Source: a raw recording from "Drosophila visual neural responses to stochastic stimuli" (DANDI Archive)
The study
The authors manipulate ion channel expression in single cell types of the fly motion-detection circuit and ask how the timing of excitatory and inhibitory inputs sets the speed tuning of motion detection. T4 (light edges) and T5 (dark edges) are direction-selective; T4 receives excitation from Mi1 and Tm3 and inhibition from Mi4 and CT1.

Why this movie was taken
It is one of many recordings, across manipulations and controls, collected to compare T4/T5 responses. This living female Drosophila melanogaster carries RNAi against the calcium channel cacophony in Mi4. T4 and T5 in the optic lobe express GCaMP6f (brighter when calcium rises), imaged by two-photon at 930 nm. Left: fluorescence, fixed contrast. Right: dF/F against each pixel's 25th percentile in the clip, from -100% (black) to +500.5% (white), so no change is dark grey. The clip covers 0-59.69 s, raw frames 1-780 of 12762, 4 averaged per frame (about 0.31 s), assuming 13 Hz (the series header says 3 Hz). Visual stimuli were used, but their type and timing here are not stored. Scale is unknown; orientation may be altered. Motion correction can leave jumps and black margins; 65 raw frames were shifted back. Horizontal stripes or uniform flicker are probably stray stimulus light. The clip was not chosen for content and may be uneventful.

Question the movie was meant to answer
Does T4/T5 calcium signal change during the clip, and if so where, when and for how long?

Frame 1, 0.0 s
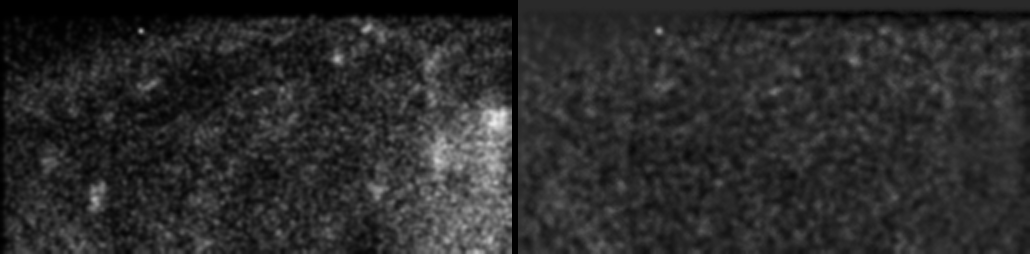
T4 and T5 neurons compute the direction of moving edges in the fly's optic lobe, T4 from dendrites in the medulla and T5 from dendrites in the lobula; both send axons to the lobula plate, whose four layers each represent one direction. In a T4 cell, known work places fast excitation from Mi1 and Tm3 at the centre of its input field and GABAergic Mi4 inhibition to one side, so the relative timing of these inputs favours one direction and a range of speeds. Cacophony is the main presynaptic calcium channel for transmitter release, so its knockdown in Mi4 probably weakens or reshapes this inhibition. T5 does not rely on Mi4 and should be less directly affected.

The T4/T5 population now appears close to its resting calcium level: dF/F is nearly uniform, with only fine grain that fits photon noise and no coherent active region. Resting GCaMP6f fluorescence is low across most of the tissue, with one broad brighter area and a few small bright patches. That area stays near baseline in dF/F, so its brightness more likely reflects dense labelled processes, higher expression or autofluorescence than a response. The neuropil and layers cannot be identified, nor T4 separated from T5.

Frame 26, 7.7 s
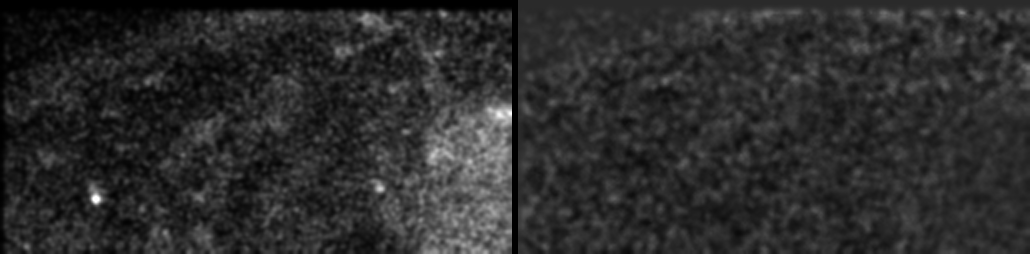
The T4/T5 population stays near its resting calcium level through these 7.7 s: dF/F never rises coherently across a layer or column. Isolated specks appear in single frames and do not persist, as expected of photon noise. The broad bright region holds steady at baseline, which supports reading its brightness as standing fluorescence rather than activity. The small bright patches only shift and change shape slightly, with no sustained dF/F rise. One looks sharper and brighter now, but small tissue movement would do this as well.

In other work, T4 and T5 have low resting calcium and respond mainly when an edge crosses their receptive fields. This quiet therefore probably means that no effective stimulus reached these cells, though weak or very brief responses could be hidden in the noise. If the knockdown has weakened Mi4 inhibition, this has not produced obvious ongoing calcium activity here; any effect on speed tuning would need motion-evoked responses to show.

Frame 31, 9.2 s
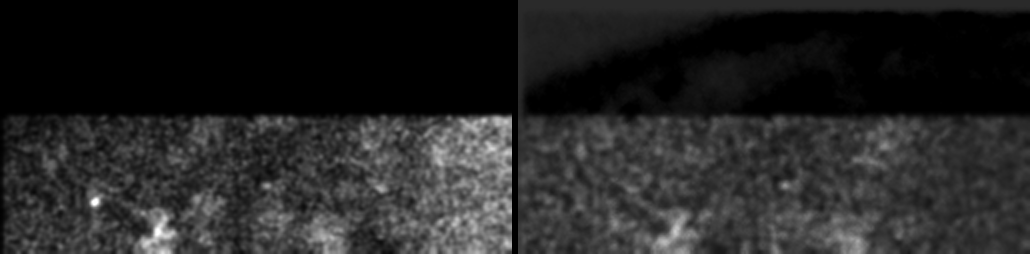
Small groups of T4/T5 neurites give their first local response of the clip. A faint patch appears in mid-tissue at 8.3 s; a branched patch near the edge of the imaged tissue is clear by 8.6 s and strengthens through 9.2 s in one place. Weaker dF/F rises come up beside the broad standing region and between it and the branched patch. The branched shape fits neurites or terminals of a few cells, and a build-up over about half a second suits calcium entry.

The black strip is missing data, not a calcium fall. The recorded field has jumped, but the compact spot and the small spot beside the standing region keep their places and brightness, so neither sideways displacement nor loss of focus explains the patches.

A diffuse brightening also begins at about 8 s. In other flies of this dataset it starts at the same time and local responses follow, so the visual display probably drives both. Altered Mi4 inhibition cannot be inferred.

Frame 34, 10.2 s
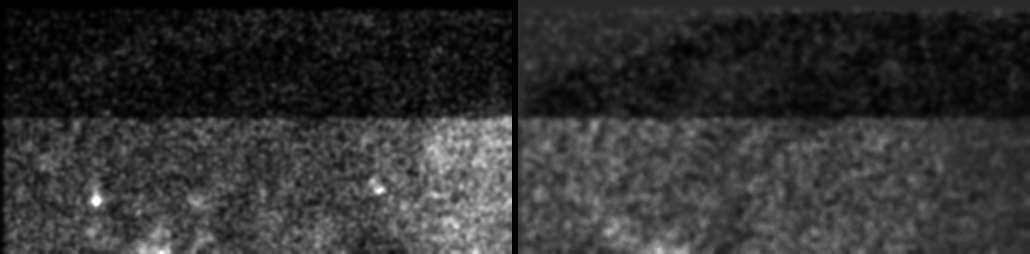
The T4/T5 neurites of the first local response calm down where they lie: the branched patch falls to less than half its 9.2 s strength by 10.2 s, and the weaker patch beside it largely fades. The compact spot and the small spot beside the standing region stay in place and bright, so displacement or loss of focus does not account for this. Calcium leaving a few neurites over about a second, as GCaMP6f would report it, does.

The diffuse rise keeps growing, as it has since about 8 s. Its dF/F is large in dim tissue and small in the standing region, yet the fluorescence added to each is nearly the same. Calcium entry would scale with the labelled indicator; added light does not, so this is almost certainly stray light, probably from the display. The dark strip with a straight edge is missing data mixed into the average. No effect of Mi4 knockdown can be read from this.

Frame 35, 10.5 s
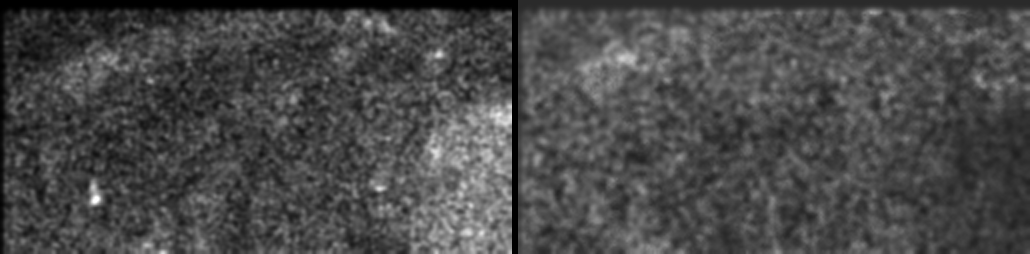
The T4/T5 population still gives no shared calcium response, but neurites at a new place, near the margin of the imaged tissue, now appear active. The patch stands above its surroundings in dF/F and lies on a faint curved band of fluorescence, with a weaker rise beside the upper part of the broad standing region. Grouped signal like this could be calcium in neighbouring T4/T5 processes. Its onset cannot be timed, because this part of the field had missing data at 10.2 s.

The diffuse rise continues to grow across dim tissue. It adds about as much fluorescence to the standing region and to the empty corner outside the tissue as to the labelled neuropil, so it is added light, not calcium. The earlier branched patch nearly disappears while the compact spot keeps its place, which completes a fade of about a second and suits calcium clearance. Stimulus light is thus probable here, but nothing can be assigned to Mi4.

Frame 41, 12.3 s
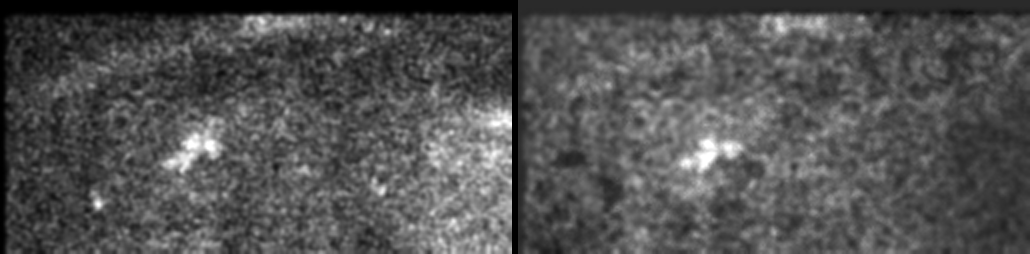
T4/T5 neurites now give the clearest local responses so far, and these appear in sequence. The curved marginal band brightens along its length until about 11.4 s, then fades. Deeper in the tissue, an elongated patch emerges faintly at 11.1 s on the side nearer the standing region and is strong in both fluorescence and dF/F by 11.4-11.7 s. At 12.0 s a second bright area lies beside it, farther from the band; by 12.3 s the first is nearly gone and a lobed cluster remains farther inward, toward the compact spot.

A moving edge could do this by driving neighbouring columns in turn through the retinotopic map, with GCaMP6f decaying behind it. The added light keeps climbing through the sequence, as it would if a light edge were steadily filling a display; T4, which prefers such edges, would then be the likelier source, but this is a guess. The compact spot and standing region shift far less than this activity, so sideways movement or uniform stray light cannot explain it. No Mi4 effect can be assigned.

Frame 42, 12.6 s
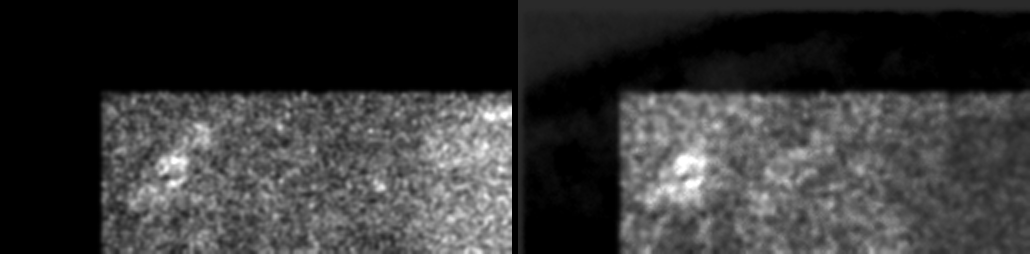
The T4/T5 neurites carry the local response one step farther along the same inward line. The lobed cluster gives way to a small ring around a dim centre, with weaker extensions on either side in a diagonal row, and its strongest part lies farther from where the marginal band was. The recorded field has jumped again, but the small standing spot beside the broad bright region keeps its place and brightness, so neither misalignment nor defocus explains the change. Activity passing to neighbouring columns could. The ring may be looped neurites or, more speculatively, a cell body whose nucleus excludes GCaMP6f.

The diffuse brightening, growing since about 8 s, reaches its highest level so far. It is again large in dF/F only where tissue is dim, as added light would be. The marginal band and compact spot lie in the missing data, so their activity is unknown. No Mi4 effect can be inferred.

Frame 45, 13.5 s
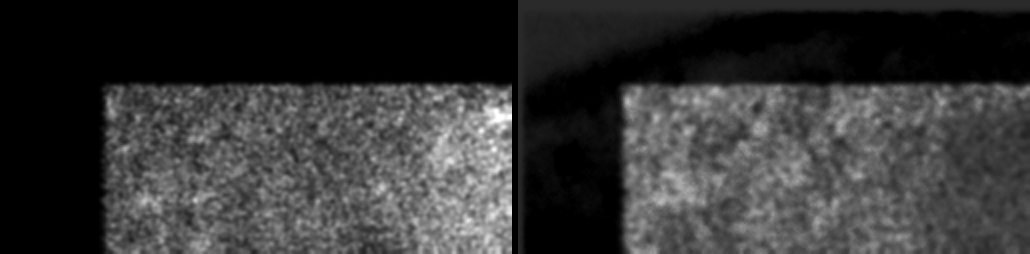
The T4/T5 neurites finish their first inward sequence here: its brightest part shifts once more, then fades to near the surrounding level. By 12.9 s the ring has given way to a short, wavy process at the inner end of the same path, strong in both fluorescence and dF/F. It weakens in place by 13.2 s, and only a faint patch remains at 13.5 s. That fade over about 0.6 s suits calcium clearance reported by GCaMP6f. Together with the steady progress since 11.1 s, about two seconds along one line, it suits an edge driving successive columns.

The small spot beside the broad bright region varies only within its ordinary range, so nothing here shows the tissue leaving focus. The ring's brief life makes my cell-body suggestion less likely. The added light stops growing as the sequence ends, and stays high in dim tissue, which fits an edge that has finished crossing a display. No Mi4 effect can be inferred.

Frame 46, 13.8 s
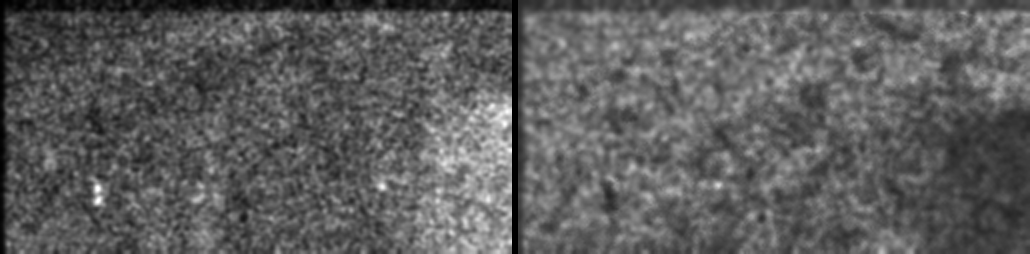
The T4/T5 neurites show no clear local response at 13.8 s: with nearly the whole field back in view, no patch stands out along the inward path or the marginal band. The sequence has therefore ended. The compact spot and the small spot beside the broad bright region reappear close to their earlier places and at ordinary brightness, so the tissue is still in focus and calcium clearance is the simplest reading of the preceding fade.

dF/F stays raised almost evenly across dim tissue, yet is low in the standing region and at the compact spot. Calcium entry shared by T4/T5 cells need not follow baseline brightness so closely, whereas added light would. Because the rise persists without large missing margins, it is not a by-product of averaging shifted frames; stray light from the visual display fits. The compact spot therefore behaves as a standing structure, and no Mi4 effect can be inferred.

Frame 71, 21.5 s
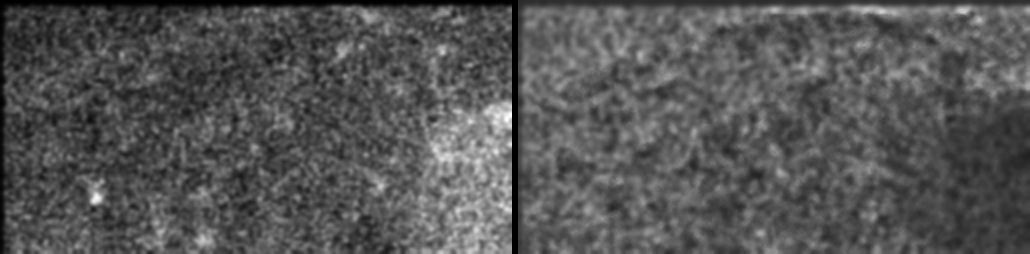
The T4/T5 neurons show no sustained local response from 13.8 to 21.5 s; nothing like the earlier sequence along the inward path returns. A small vertical dF/F patch appears at 16.3 s near the edge of the imaged tissue but is absent at 15.1 and 17.8 s. It could be a brief calcium rise in one neurite, though one sighting cannot separate that from noise.

The diffuse rise is level until about 20.6 s and only then starts to fall. A plateau of some seven seconds is not the tail of a GCaMP6f response, which usually clears within about a second, but a display left bright would give it; other flies of this dataset hold the same plateau over the same seconds. Steady light without moving edges should drive T4 and T5 little, and they are indeed quiet. Faint patches near the standing region become more distinct as the light begins to fall. The thin bright dF/F line at the margin is probably a registration edge. No Mi4 effect can be read from this quiet period.

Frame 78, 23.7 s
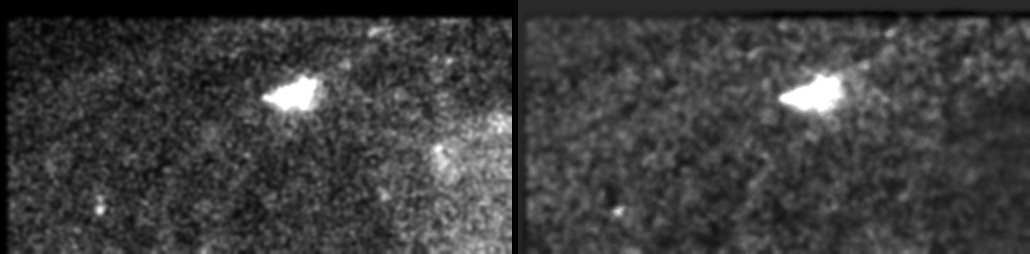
One small group of T4/T5 neurites gives the strongest local signal so far. At 23.1 s its site is quiet, with only a faint rise closer to the standing region. By 23.4 s a tapered, lobed patch exceeds the dF/F scale, and by 23.7 s it has broadened and filled in. A faint thin process runs from it toward the tissue margin, so this is probably a labelled terminal or branch. Calcium entry through voltage-gated channels during a strong depolarisation could raise GCaMP6f this quickly from a low baseline. Saturation hides the peak, and only the rise is seen so far.

The tissue shifts slightly as the patch appears: the compact spot's dF/F has a bright side next to a dark one. The shift is far smaller than the patch, so it cannot create it, though a process entering focus is not excluded.

The added light falls from about 21 s, before and around the response, and it falls at the same time in other flies. That fits a dark edge crossing the display, which would favour T5, but this is a guess. No Mi4 effect can be inferred.

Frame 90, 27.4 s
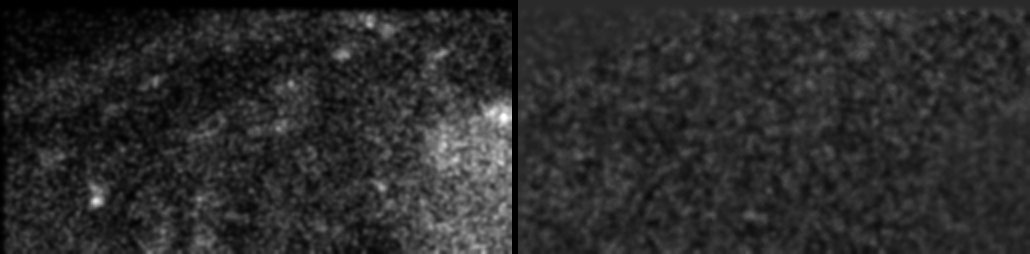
One group of T4/T5 neurites completes the clearest candidate response so far, and activity again passes inward. By 24.3 s the first patch has dropped from above the dF/F scale to a weak lobed signal in the same place, while a strong patch appears deeper in the tissue, joined to it by a thin process. At 24.9 s both are weak and linked by a diagonal strand; the outer one lingers at 25.5 s, traces remain at 26.2 s, and baseline returns by 26.8 s.

This decay in place, with the compact spot and standing region nearly still, makes calcium entry and clearance more likely than a process crossing focus, though depth shifts could still shape it. A moving edge driving neighbouring columns, or spread between connected branches, could produce the order.

The diffuse rise also disappears, and faint spots remain without dF/F increase, consistent with lost background light over resting labelled structures. No Mi4 effect can be assigned.

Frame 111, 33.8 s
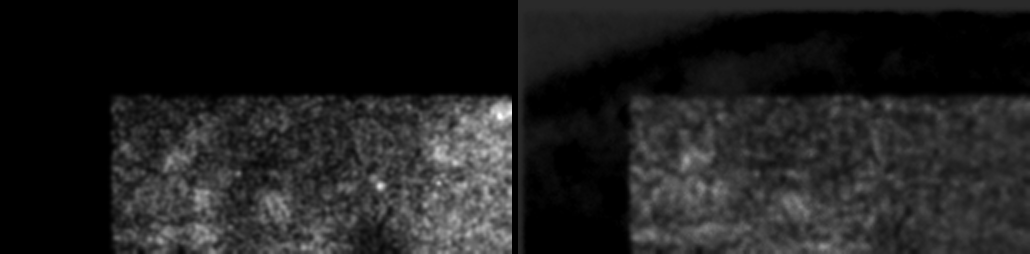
The T4/T5 neurons stay near rest until about 31.7 s, then a local response begins in mid-tissue. At 32.6 s two roughly parallel bands, one along the tissue margin and one deeper, rise modestly in dF/F while the standing region stays near baseline. The tissue is displaced in that frame, which explains the compact spot's strong dF/F and part of the marginal band; the deeper band survives this and could be low-level calcium entry across neighbouring processes.

From 32.9 to 33.5 s a compact patch stands out in mid-tissue, between the compact spot and the standing region. The spots are back in place by then, so displacement does not explain it. It lies where neurites were active near 12.3 and 24.6 s, so the same group is probably responding again. By 33.8 s it is weaker, beside other faint patches, in a frame whose margin is missing.

The added light starts to rise again at about 32.9 s, with the local response. No Mi4 effect can be inferred.

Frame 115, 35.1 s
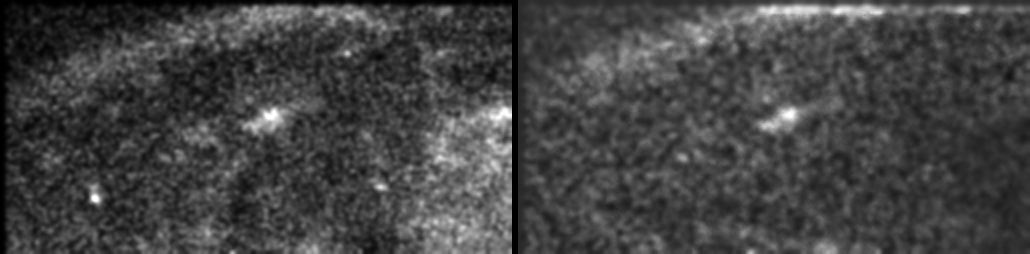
T4/T5 neurites give another sequence, this time running outward, from near the compact spot toward the broad standing region in about a second. A lobed cluster brightens at 34.2 s and is mostly gone by 34.5 s, when a strong tapered patch appears farther along. That patch weakens in place at 34.8 s as a third comes up beyond it; by 35.1 s the third is brightest and the second has faded. Another site deeper in the tissue peaks near 34.2 s and declines.

The sequences of 11-13 s and 23-25 s ran the opposite way. Except at its inner end, this one follows a parallel strip slightly deeper in the tissue. An edge moving in the opposite direction would do this: T4 and T5 cells of each preferred direction end in their own lobula plate layer (PMC7069908), and neighbouring layers can carry opposite directions. The layers themselves are not identified here. Random brain movement would hardly retrace the line in reverse, and the small spot beside the standing region keeps its place. No Mi4 effect can be assigned.

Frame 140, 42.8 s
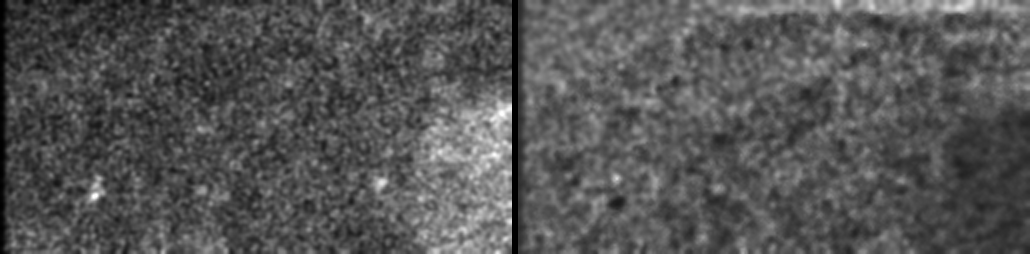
The T4/T5 neurites carry the outward sequence one step farther before they fall quiet. After the patch of 35.1 s, the signal moves on at 35.4 s and at 35.7-36.0 s lies in a looser cluster near the standing region, almost at the tissue margin; it is nearly gone by 36.3 s. The marginal band, still raised at 35.1-35.4 s, fades with it. The compact spot and the standing region stay near their places, so the progression and loss suit an edge reaching the last columns and calcium clearing behind it. No compact site stands out afterwards.

The added light pauses near 36 s, climbs again to a plateau by about 37.5 s and stays level to 42.8 s. As in the earlier plateau, T4/T5 cells are quiet while the light is steady. Local sequences so far fall during a rise, a fall and another rise. Light and dark edges crossing a display would do this, driving T4 and T5 respectively, but that is a guess.

The compact spot's paired bright and dark dF/F at 42.8 s indicates slight displacement. No Mi4 effect can be assigned.

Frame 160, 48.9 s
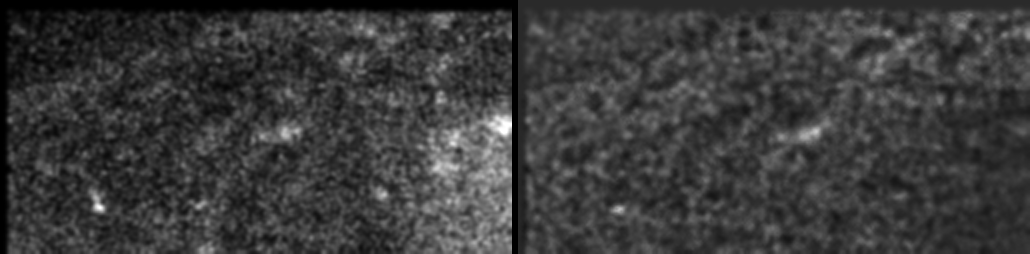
T4/T5 neurites give a fourth local response after quiet through 45.8 s, and it again runs outward. At 46.2-46.5 s a compact patch deep in the tissue, level with the compact spot, goes from baseline to beyond the fluorescence scale within one frame. By 46.8 s it has faded to a lobe, with a weaker, rounder patch on the side toward the tissue margin. A streak at 47.1 s becomes a second very bright, elongated patch at 47.4 s, farther toward the margin, which weakens by 47.7 s and is faint at 48.0 s. The compact spot barely moves, so calcium entry and clearance in successive neurites fit best.

This order and strip match the third sequence, not the first two. The elongated remnant at 48.9 s lies at the 47.4 s site; slight displacement exaggerates it, but a weak signal lingers there.

The added light falls during the response. With rises and falls alternating every 12 s or so, and direction changing after each pair, a light edge then a dark edge in one direction, followed by both in the other, is a likely stimulus, though its timing is unrecorded. No Mi4 effect can be assigned.

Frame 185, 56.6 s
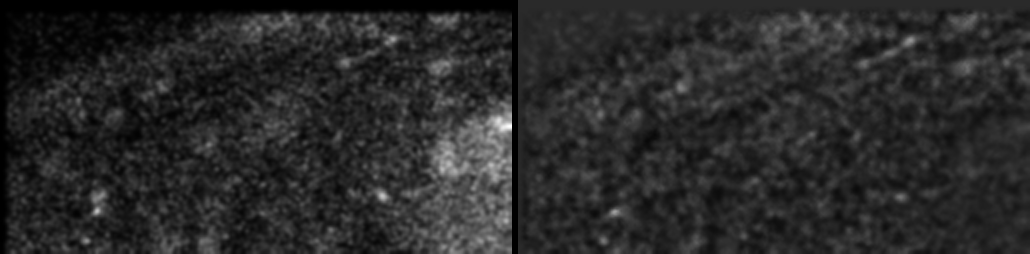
The T4/T5 neurites return to local rest after the fourth response, but one site does so slowly. The elongated patch still has a weak signal at 49.2-50.5 s, where the strongest activity lay at 47.4 s, and reaches the level of its surroundings by about 52 s. This is longer than GCaMP6f alone usually takes to clear, so calcium may stay slightly raised in that process, or weak input may persist. The added light has gone by about 51 s and stays low, and no compact site responds, again like the quiet stretch after 26.8 s.

At 55.4 s the compact spot and other standing spots, including the one beside the bright region, show small dF/F rises together. The whole field is slightly displaced then, which accounts for them.

The thin neurite and weak bands near the tissue margin at 56.6 s come with a displacement of similar size. The neurite was faintly visible at 51.4 s and its rise is not distinct once this shift is allowed for, so it is not evidence of calcium entry. No Mi4 effect can be assigned.

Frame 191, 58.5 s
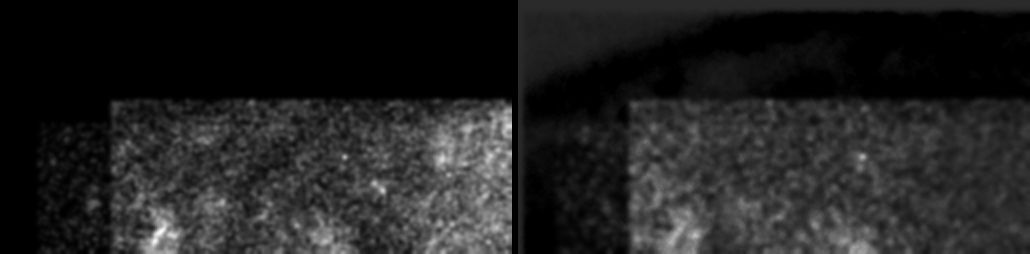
T4/T5 neurites begin a fifth local response, and it repeats the opening of the first. A patch below the compact spot rises by 57.2 s, becomes a short oblique process by 57.8 s and peaks near 58.2 s; a weaker patch farther toward the standing region rises with it. Both lie where the branched patch and its neighbour responded at 8.6-10.2 s, about 48.6 s earlier, and the two episodes match closely in pattern. A repeating edge that drives the same neurites explains this better than chance movement.

The onset falls within the first moments of the added light's new rise, at about 56.9 s, and before the field jump at 58.2-58.5 s. The field is slightly displaced until 57.8 s, but the patches survive this. Refocusing remains possible but would have to repeat as well.

The marginal band brightens weakly until 57.8 s, partly from displacement; the later dark area is missing data. The light rise is again weakest in dF/F in the standing region. No Mi4 effect can be assigned.

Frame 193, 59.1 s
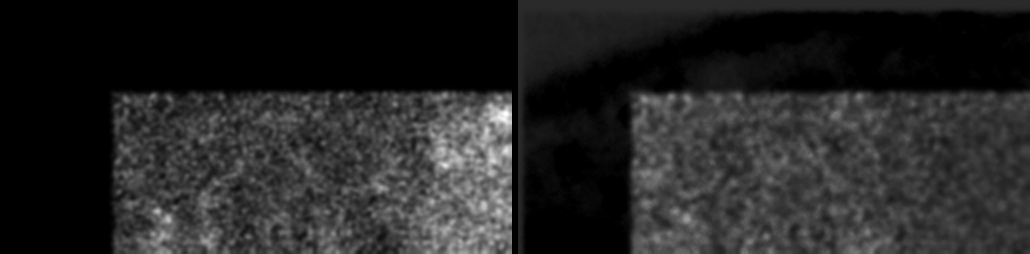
The T4/T5 neurites lose most of the deep part of their fifth response within about 0.6 s. The short oblique process is sharp and raised in dF/F at 58.5 s, becomes a blurred patch at 58.8 s, and leaves only a weak cluster by 59.1 s. The weaker patch toward the standing region is nearly gone by 58.8 s. This speed suits calcium clearance reported by GCaMP6f, and the same sites faded in a similar way by 10.5 s. The blur at 58.8 s comes at least partly from averaging displaced frames. The small spot beside the bright region also looks blurred, but its total signal is not unusually low, so a depth change is not shown, only possible.

The added light continues to rise, still weakest in dF/F in the standing region, so it does not fade with the local response. The compact spot and margin are now in missing data at 59.1 s. No Mi4 effect can be assigned without stimulus timing and controls.

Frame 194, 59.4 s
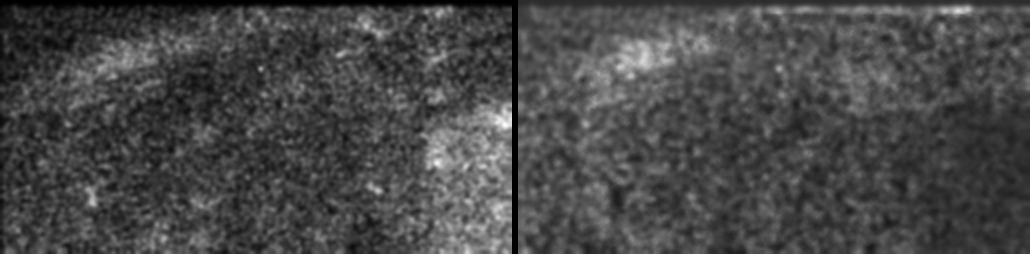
The T4/T5 neurites along the tissue margin have a raised dF/F signal as the full field returns, while the deep sites of the fifth response stay weak. The marginal band exceeds its surroundings along a curved stretch and is also brighter in fluorescence, with no displacement in this frame, so calcium entry into neighbouring processes is likely. It was hidden at 59.1 s, so this could be a renewed rise or one continuing from before the jump. The same stretch became active at 10.5 s, just after the same deep sites faded, so the first sequence is repeating step by step about 49 s later, as neurites driven by a repeated edge would.

The small spot beside the standing region is sharp again. The oblique process does not return with it, which favours calcium clearance for that loss. The compact spot is near its place, with a dark dF/F edge that fits slight displacement. The added light holds steady and stays lowest in dF/F in the standing region. No Mi4 effect can be assigned.

